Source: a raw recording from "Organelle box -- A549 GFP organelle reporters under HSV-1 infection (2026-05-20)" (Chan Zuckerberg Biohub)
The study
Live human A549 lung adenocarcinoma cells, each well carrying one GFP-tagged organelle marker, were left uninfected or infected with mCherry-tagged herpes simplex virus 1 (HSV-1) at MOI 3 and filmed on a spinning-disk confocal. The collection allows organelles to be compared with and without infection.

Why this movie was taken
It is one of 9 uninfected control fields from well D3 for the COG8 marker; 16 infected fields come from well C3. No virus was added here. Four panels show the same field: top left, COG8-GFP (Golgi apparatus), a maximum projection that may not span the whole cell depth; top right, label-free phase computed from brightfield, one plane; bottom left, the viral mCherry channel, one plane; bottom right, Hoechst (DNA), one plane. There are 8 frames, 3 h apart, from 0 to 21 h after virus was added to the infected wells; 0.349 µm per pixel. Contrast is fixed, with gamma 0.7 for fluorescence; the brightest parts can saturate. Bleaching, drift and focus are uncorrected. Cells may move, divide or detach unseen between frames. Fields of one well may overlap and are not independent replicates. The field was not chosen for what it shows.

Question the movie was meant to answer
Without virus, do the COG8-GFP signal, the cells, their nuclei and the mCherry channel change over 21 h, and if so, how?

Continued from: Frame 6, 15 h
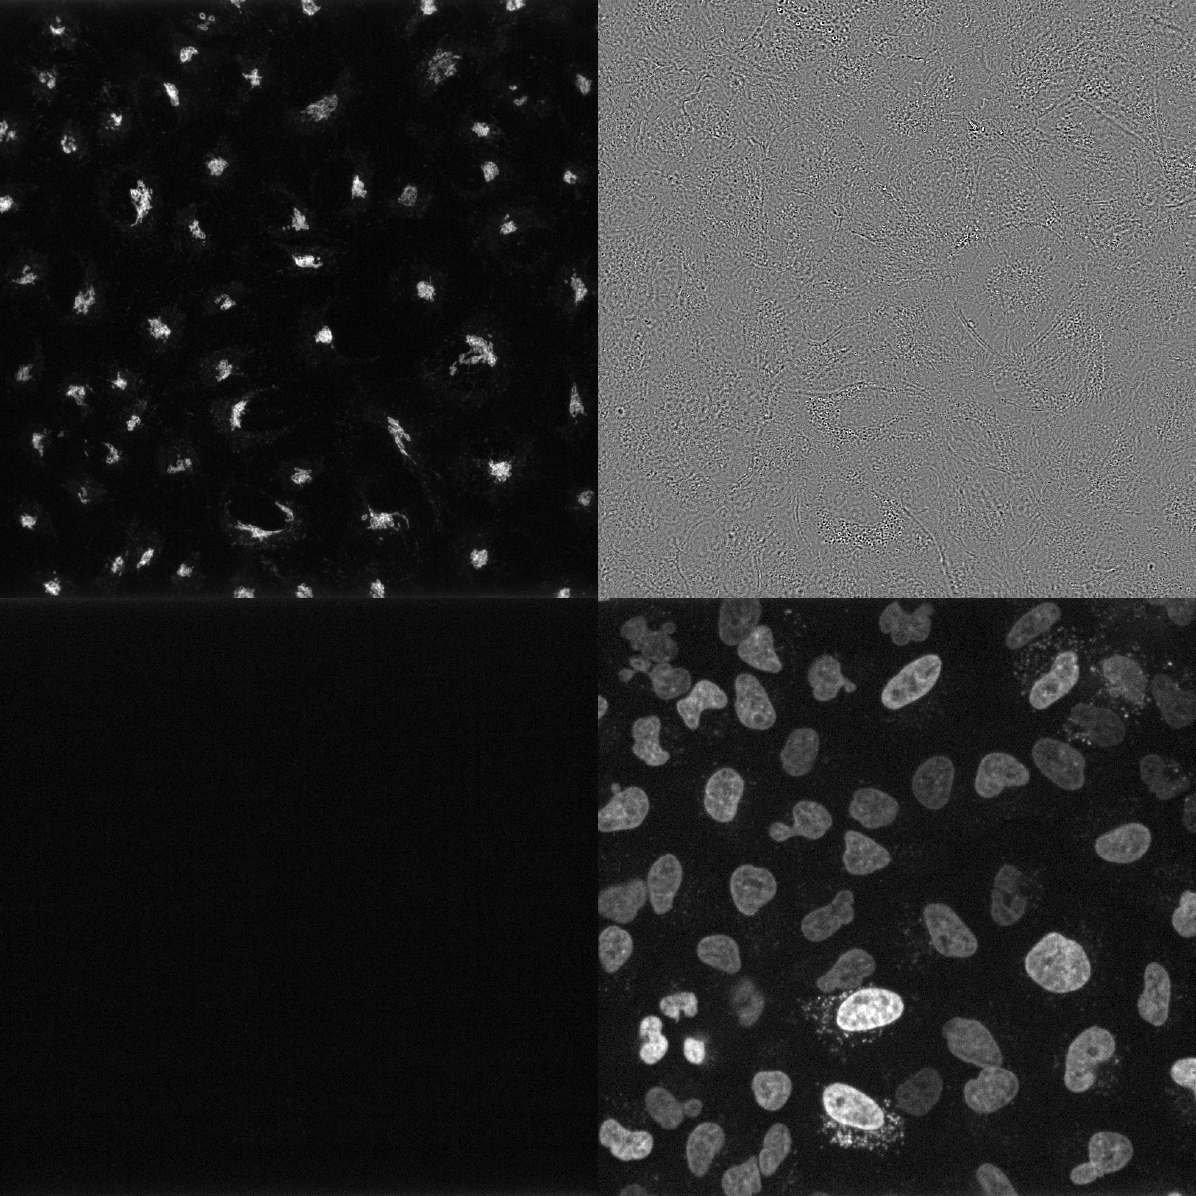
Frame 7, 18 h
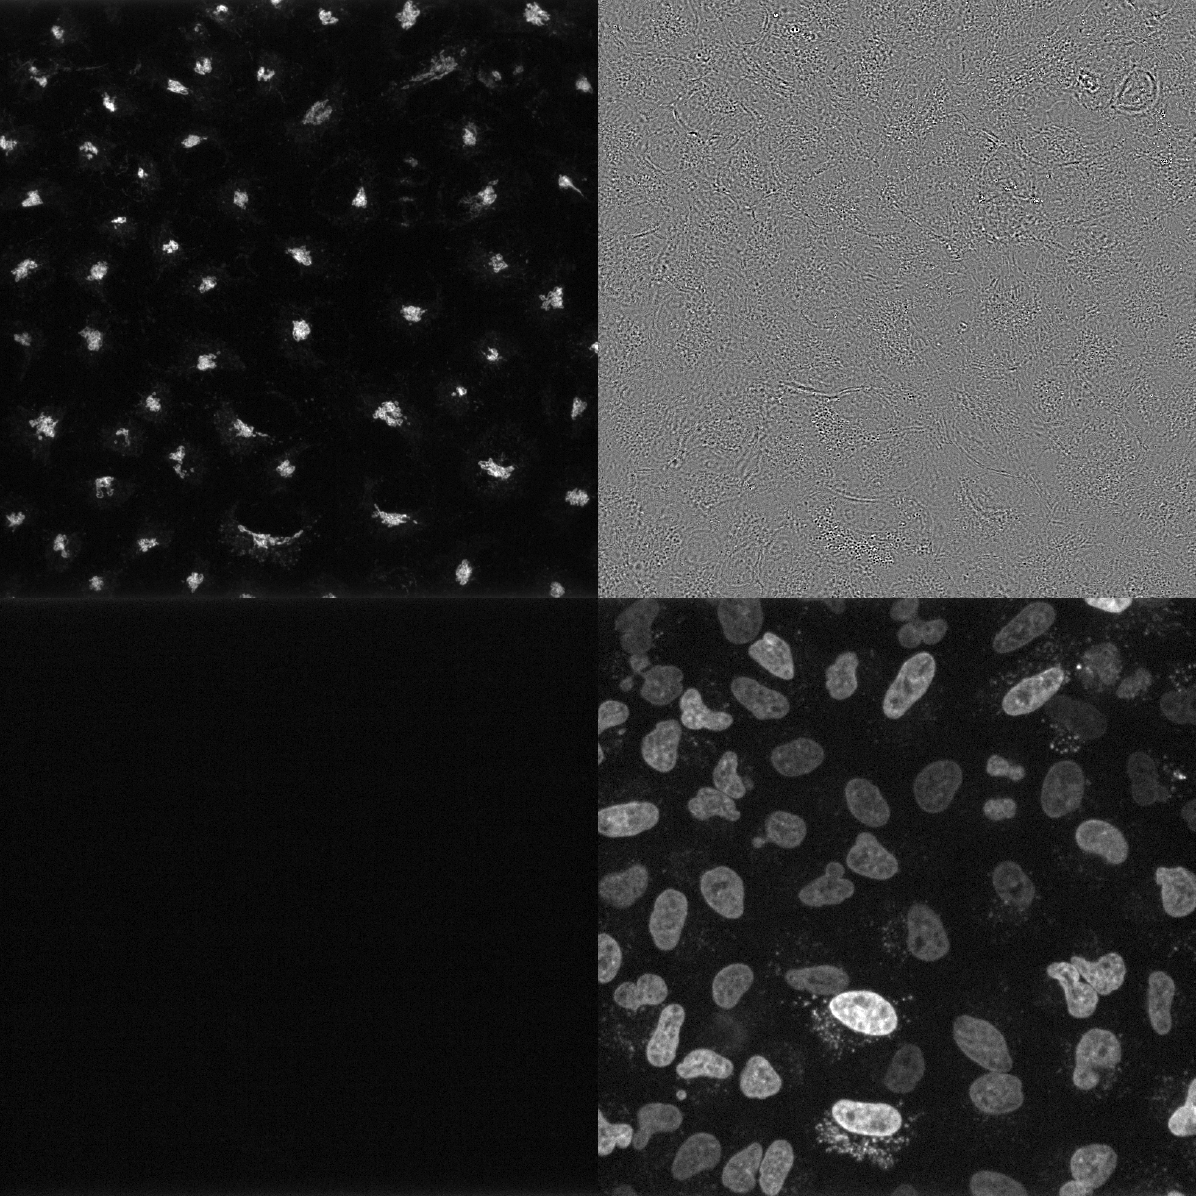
Three more cells have probably divided since 15 h, with Golgi recovery at different stages in their daughters. The large round nucleus to the right has given way to two lobed, touching nuclei, each with a compact COG8 patch, supporting the late G2 reading. At upper left, another single nucleus with a loosened Golgi is replaced by a touching pair with small patches on opposite sides. In the upper right half, two small nuclei lie where there was one, with only faint COG8 clusters around them: probably the most recent division, its ribbons still gathering.

At least two of the three bright lower-left nuclei appear to have enlarged and dimmed, consistent with post-mitotic decondensation rather than apoptosis; the third is hard to trace, so the three-way division stays tentative. Near the top right, a newly rounded cell contains weakly stained, uncondensed DNA beside a compact granular body, possibly stressed or detaching. The sheet otherwise stays closed, and mCherry stays at background.

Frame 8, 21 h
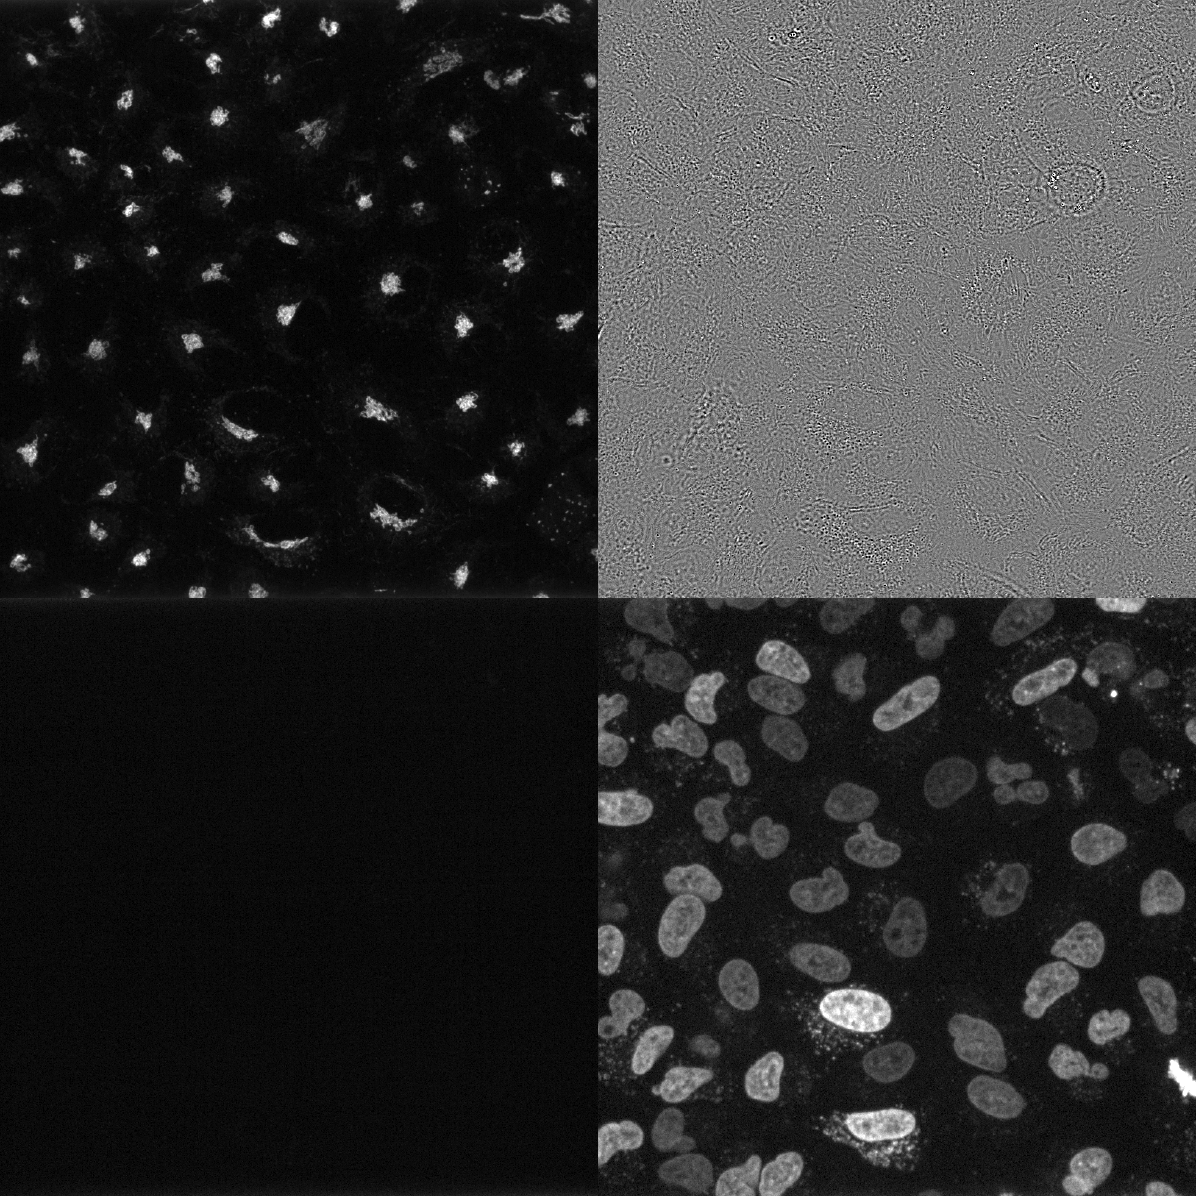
The sheet is still proliferating at the end of the control. Two cells have entered mitosis since 18 h and disassembled their Golgi: one in the upper right has rounded up, its oval nucleus replaced by a narrow plate, probably metaphase seen edge-on, and its COG8 patch by puncta. At the right edge, a strongly Hoechst-stained nucleus has condensed into a plate, with puncta beside it.

At lower right, a single lobed nucleus with a broad Golgi has given way to two smaller nuclei, each with a compact patch, so it probably divided unseen. The small upper-right pair now has clearer COG8 patches, as expected of regathering ribbons, but its nuclei are markedly lobed, perhaps from imperfect chromosome segregation. Another Golgi has spread from an arc to encircle its interphase nucleus.

A few cells may be dying. The rounded top-right cell persists, and the granular body near it now stains strongly with Hoechst, consistent with condensed chromatin. At lower left, a coarse granular patch has appeared in phase over a shrunken, dim nucleus that no longer has a clear COG8 patch of its own.

Over 21 h, then, uninfected cells multiplied and closed the sheet while COG8 dispersed and regathered mainly around division. Most cells still hold compact but smaller Golgi: total COG8-GFP in the field is nearly unchanged while nuclei doubled. mCherry stayed at background.

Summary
A549 cells keep the Golgi as a ribbon beside the nucleus, where COG8 probably helps return resident enzymes to their cisternae, and they take it apart to divide. At 0 h most cells held one compact COG8 patch, and open gaps covered about 13% of the field. Cells spread and migrated into these gaps, leaving two small openings (under 2%) at 6 h and none by 12 h, with division adding cells, most sharply between 6 and 9 h. The nuclei in the field roughly doubled, from about 30 to about 65, though some cells may have moved in.

Mitotic cells caught at 9, 12 and 21 h had replaced their COG8 patches with puncta and haze. The upper-left anaphase and bottom metaphase cell at 12 h were succeeded by interphase nuclei with compact Golgi at 15 h, so ribbons probably re-form within 3 h. In other cells, mitotic kinases including CDK1 drive this disassembly. Several Golgi loosened in the frame before their cell divided (6, 15 and 18 h), fitting the ribbon unlinking that other cells need in G2 to enter mitosis (PMC9263219). Others loosened or encircled the nucleus and regathered without division, so looseness alone does not mark mitosis.

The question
Yes: without virus, the cells, nuclei and COG8 distribution change. Cells close the sheet (0, 6, 12 h) and proliferate throughout. Nuclei become more numerous, closer packed, smaller and more lobed, and their median Hoechst signal falls by nearly half, through dye dilution, bleaching or both. COG8 disperses in mitosis and regathers. Its total signal in the field stays within about 10% while nuclei double, so the amount per nucleus roughly halves and the median patch shrinks from about 43 to 25 µm². Signal per nucleus halves similarly in a second uninfected field of this well. mCherry stays at background throughout; in an infected field the same channel rises clearly by 9 h, so it could have shown virus.

The movie answers clearly for mCherry and sheet growth, and reasonably for COG8. Synthesis, dilution by division and bleaching cannot be separated, the brightest patches saturate slightly, dispersed COG8 may fall below detection, and 3 h gaps hide parentage. One field cannot define the effect of infection, but smaller, dimmer Golgi per cell should not be credited to virus without allowing for growth.

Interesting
Two neighbouring cells with intense Hoechst staining and perinuclear puncta appear to persist undivided from 0 to 21 h, their Golgi drawn into arcs or rings. They may be arrested or polyploid, or export Hoechst poorly. Persistence is fairly certain; the cause is a guess. DNA-content measurement, EdU labelling and ABCG2 inhibition, which should brighten the neighbours if efflux explains the difference, would help.

Lobed nuclei and small satellite bodies become commoner from 9 h, often in probable new daughters, such as the upper-left multilobed pair at 15 h. This favours missegregation or faulty nuclear re-formation, perhaps worsened by light and Hoechst; strong illumination causes mitotic defects in other human cells (PMC10620154). Crowding remains possible. I am moderately sure of the trend, though a few were lobed at 0 h. Dye-free cells with fewer exposures, plus lamin and centromere staining, would separate these.

One bright lower-left nucleus at 12 h is succeeded by three small bright nuclei at 15 h, each with its own COG8 cluster. This may be an unequal tripolar division that also partitioned the Golgi three ways. Confidence is low to moderate, because mitosis was not seen. Imaging every few minutes with a centrosome marker would test it.

